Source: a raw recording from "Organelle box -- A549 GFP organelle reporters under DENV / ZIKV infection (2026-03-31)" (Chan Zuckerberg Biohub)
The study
Live A549 human lung adenocarcinoma cells, each well carrying one GFP-tagged organelle marker, are imaged in 3D every 6 h on a spinning-disk confocal in Dengue-infected, Zika-infected and uninfected wells. The collection allows organelles to be compared across these conditions. Nobody chose this field for what it shows, so it may be uneventful.

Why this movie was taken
It is one of nine fields of the Dengue well (C2) with this marker; fields of one well may overlap and are not independent replicates. Left: GFP-tagged TOMM20, marking the mitochondrial outer membrane, as a maximum projection that may not span the cells' whole depth (gamma 0.7, fixed contrast; the brightest parts can saturate). Right: label-free phase of the same field, one plane. There are 4 frames, at 0, 6, 12 and 18 h after the first; 0.352 µm per pixel. Filming began a few hours after virus was added; the exact delay and dose are not given. No channel reports which cells are infected. Cells can move, divide or detach unseen between frames. No bleaching, drift or focus correction was added.

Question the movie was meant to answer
Do the mitochondrial marker's distribution, shape or brightness, or the cells' number and appearance in phase, change over 18 h in a Dengue-exposed well, and if so how?

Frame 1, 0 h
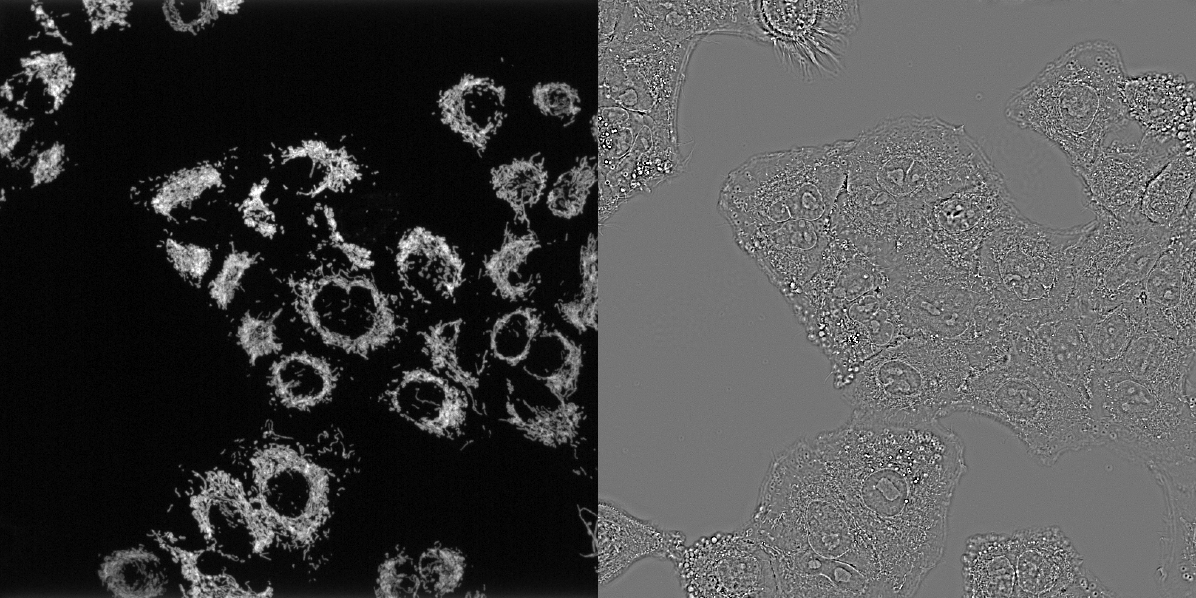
These A549 cells are lung epithelial cells that grow as cohesive islands, and GFP-TOMM20, a receptor subunit of the protein import machinery, outlines their mitochondria. Mitochondria make ATP, buffer calcium and carry MAVS, the outer-membrane adaptor that relays RNA-virus detection into interferon signalling. Fusion by mitofusins and fission by Drp1 set their length, and microtubule motors set their position. Dengue replicates on ER membranes, which contact mitochondria; other work reports both elongation, through reduced Drp1 activity, and fragmentation, through mitofusin cleavage by the viral protease. The series asks whether either change, or cell loss, emerges here.

At this first time point, the cells look largely healthy: they are flat and joined, with thin spread margins and clear nuclei and nucleoli in phase. Their mitochondria crowd around the nucleus as rings or one-sided caps of short rods and tubules, with a few long threads reaching outward, leaving most thin peripheral cytoplasm nearly empty. Network shape already varies between neighbours, so fragments alone cannot identify infection. Some cells hold many refractile granules, probably lipid droplets or vesicles, and one rounded cell at the upper edge remains tethered by retraction fibres, consistent with mitosis or early detachment. Virus was added hours earlier, so this is not a true pre-infection baseline.

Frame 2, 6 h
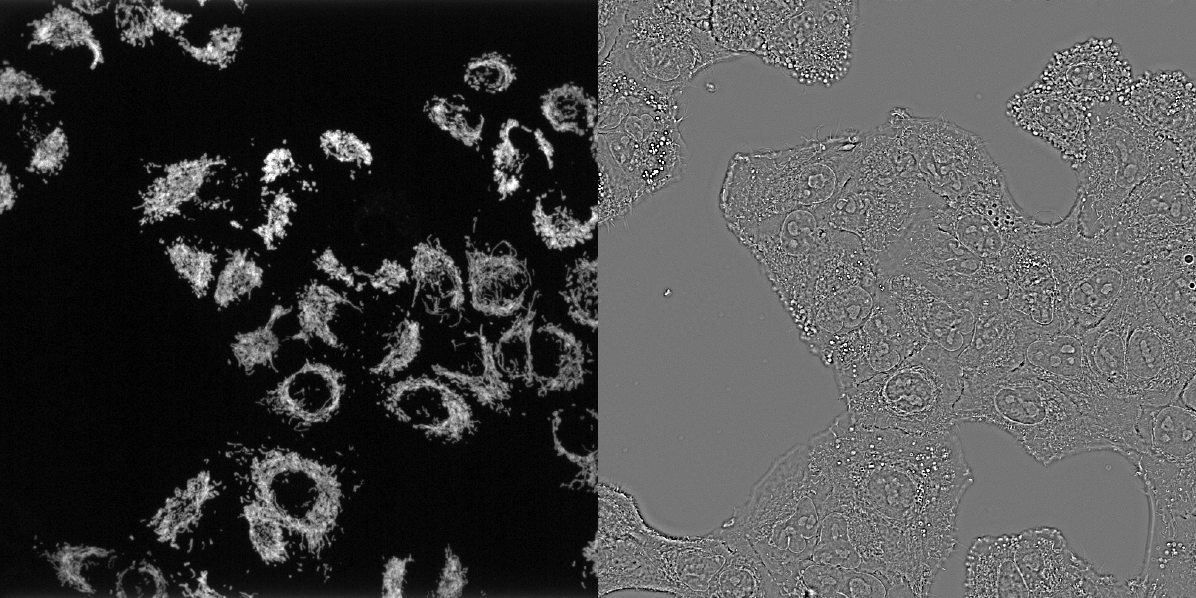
The islands are growing by division while staying intact, and this also reshapes the mitochondrial networks. At the centre of the main island, the large cell that had one nucleus inside one broad TOMM20 ring has given way to two nuclei lying side by side with a membrane line between them and a mitochondrial cap on each outer flank: almost certainly daughters of a mitosis that fell between frames. In the upper-right lobe, one broad flat cell has likewise been replaced by two smaller cells with separate networks, again probably daughters. Granular, spread cells now occupy the site of the rounded upper-edge cell, which favours mitosis over detachment.

Along the upper part of the central island, larger caps and strips have given way to more numerous compact clumps of short, thick TOMM20-marked pieces, only slightly brighter on average than the networks there before, whereas neighbours deeper in the island carry longer, finer threads around and over the nucleus. Packing after division would explain the clumps, since mitochondria fragment for mitosis and daughters are small; fission, swelling or retraction toward the nucleus could look the same, and crowding could brighten them without extra TOMM20. With no infection reporter, neither form can be assigned to Dengue.

The likely daughters in the upper-right lobe, and the cells where the rounded cell had been, now carry refractile beads along their free margins. The beads may be membrane or vesicles left by rounding and re-spreading, or a mild stress response. No cell loss is evident.

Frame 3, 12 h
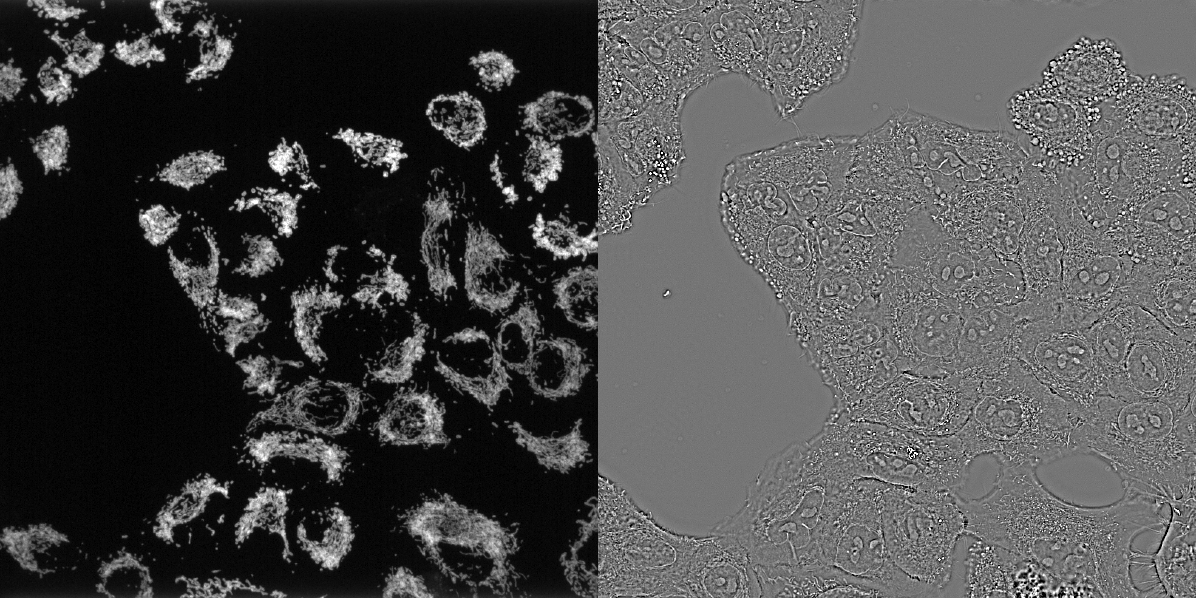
The epithelium is still spreading and dividing, with cells now covering about three-quarters of the field, which argues against widespread death so far. Cells have filled the notch between the central island and the upper-right lobe, and they bridge the gap between the central and lower-right islands, leaving two rounded openings and, farther right, a narrow slit crossed by taut fibres where two cell edges are meeting. A broad, thin cell in the bridge holds a dense network of fine TOMM20-marked tubules, so it is probably migrating or spreading on an intact cytoskeleton. The large ringed cell of the lower island has been replaced by two cells separated by a sharp boundary, one with an arc of mitochondria above its nucleus and one with a cap. Division is the likeliest explanation, although it was not seen.

Beside the bridge, where a small island with beaded margins had been, a coarse mass of strongly refractile vacuoles has appeared, with a faint diffuse TOMM20 haze next to it instead of threads or rods. It is probably a dying cell or its remains, though the edge of the field cuts it.

The mitochondria elsewhere remain mixed, with no shift shared across the field. Some cells hold long, parallel threads, while close neighbours have short, beaded rods packed beside the nucleus, suggesting that fission–fusion balance and transport are set cell by cell.

The upper-right cells keep the beaded margins they had at 6 h, without a clear further increase, and short mitochondria ring the nucleus in one. The margin of the upper-left island where the rounded cell had been is less beaded than at 6 h, so granularity is not rising everywhere and does not identify Dengue infection.

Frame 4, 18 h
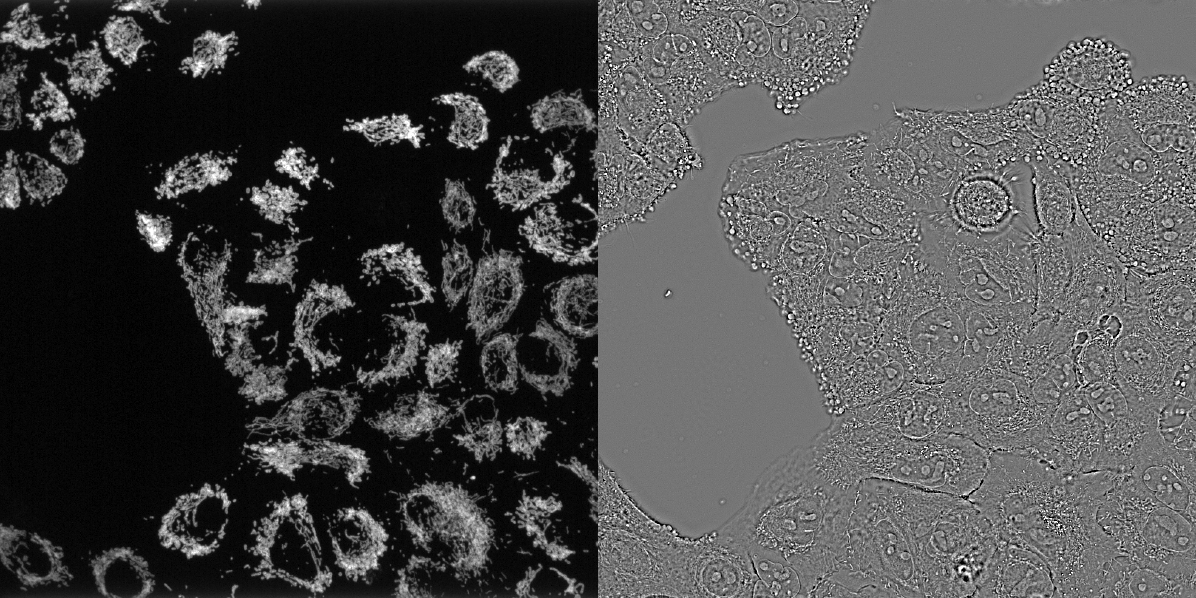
The epithelium keeps closing its gaps and probably dividing, with no sign of mass death by 18 h. Spreading cells have sealed the openings between the central and lower-right islands. Right of centre, the broad triangular and crescent TOMM20 networks have been replaced by three compact ones, two of them side by side, and nearby a tall cell with long parallel threads has given way to two smaller cells end to end. Both changes are plausible outcomes of missed divisions, although the movie does not give the lineages.

A newly rounded cell in the upper island, about 19 µm across and tethered by retraction fibres, is probably in mitosis, although early detachment would look similar. It shows almost no TOMM20 signal, but this is not a mitochondrial loss: a flat cell at almost the same place has shown only a trace of signal since 0 h, so the rounded cell is probably that low-expressing cell. The rounded cell at 0 h kept a visible ring of TOMM20, so rounding does not by itself lift mitochondria out of the projection.

A small, dark, vacuolated body with a faint diffuse TOMM20 haze lies within the lower island, about 25 µm from the mass seen at 12 h. It may be remains of a dead cell resting on or taken up by its neighbours. Small haloed bodies at the right of the central island could be blebs or vacuoles.

Mitochondria remain mixed: long threads and short, thick rods persist in neighbouring cells, with no shared brightening, fragmentation or collapse. Refractile beads, present before only along parts of the left free edge, now line most of it and have returned at the upper-left margin, while one upper-right cell has flattened into the sheet. Over 18 h, this field shows no coherent Dengue effect, but without infection labels it cannot exclude one.

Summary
TOMM20 marks the outer membrane of mitochondria, whose layout reflects fusion, fission and transport along microtubules. At 0 h, these A549 cells form joined islands, with mitochondria gathered around nuclei as rings or one-sided caps and sparse thin margins. By 6 h, the large ringed cell at the centre has been replaced by two adjacent nuclei with opposed mitochondrial caps, one upper-right cell by two, and larger networks in the upper island by more numerous compact clumps; missed divisions explain this best. The rounded upper-edge cell seen at 0 h has been replaced by spread cells, favouring mitosis over detachment. By 12 h, the lower ringed cell has also become two, and cells fill the notch beside the upper-right lobe and bridge the lower-right gap, leaving openings that are closed by 18 h. One vacuolated, probably dying cell or its remains appears at 12 h, with a smaller such body nearby at 18 h. One upper-island cell is rounded at 18 h. Cell-covered area rises from about 62% to 76%, and separate TOMM20 networks from roughly 35 to 50, although inward migration could contribute. Throughout, threads and short rods coexist in neighbouring cells, while granularity rises and falls locally. The system therefore looks like a living, dividing and spreading epithelium with cell-by-cell mitochondrial remodelling.

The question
The movie answers the descriptive part largely and the Dengue part only weakly. Mitochondrial shape and distribution change in individual cells, mostly where cells appear to have divided or spread, but the field shows no sustained shift toward fragmentation, elongation or perinuclear collapse. Mean TOMM20 brightness over marked mitochondria stays nearly flat (down about 5%), while the marked area grows by more than a third as cells accumulate. Cells become more numerous, with one probable death. Two uninfected fields from the same experiment behave alike: covered area rises from 51–58% to 76–80%, TOMM20 brightness is steady, segment lengths are similar, and beaded margins and rounded cells occur there too. These features therefore need not reflect infection. Two other fields of this Dengue well also fill in with steady or slightly falling brightness, but one holds clusters of heavily vesiculated cells and several rounded bodies, so this field does not speak for the whole well. Without infection labels, and with few fields compared, an effect confined to infected cells cannot be excluded. In other work on Dengue, both elongated mitochondria through reduced Drp1 activity (PMC6963221) and, in A549 cells, impaired fusion through mitofusin cleavage (PMC4696832) were reported, so even the expected direction is unsettled.

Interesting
1. Refractile beads collect at free margins: on the upper-right cells from 6 h onward, and along parts of the left edge from the start, extending over most of it by 18 h. At 6 h they appear on cells that probably had just divided. They might be membrane left by rounding and re-spreading, blebs, vesicles or lipid droplets. Similar beads in uninfected fields show that infection is not required. Membrane and lipid dyes, with faster imaging through mitosis, would separate these options.

2. Neighbouring cells hold strikingly different networks, with fine threads persisting in the right interior and compact clumps near the upper edge. Recent division, local crowding or infection could contribute. I am confident of the difference but not its cause. Lineage tracking with a cell-cycle reporter, Drp1 staining and viral-protein staining would test it.

3. The rounded cell at 18 h has almost no TOMM20 signal, and a flat cell with only a trace of signal occupied almost the same place at 0, 6 and 12 h. Low marker expression is therefore much likelier than mitochondrial loss, and the 0 h rounded cell kept its ring in the same projection. Continuous tracking with a mitochondrial dye and DNA stain would confirm the identity and show whether it is mitotic.

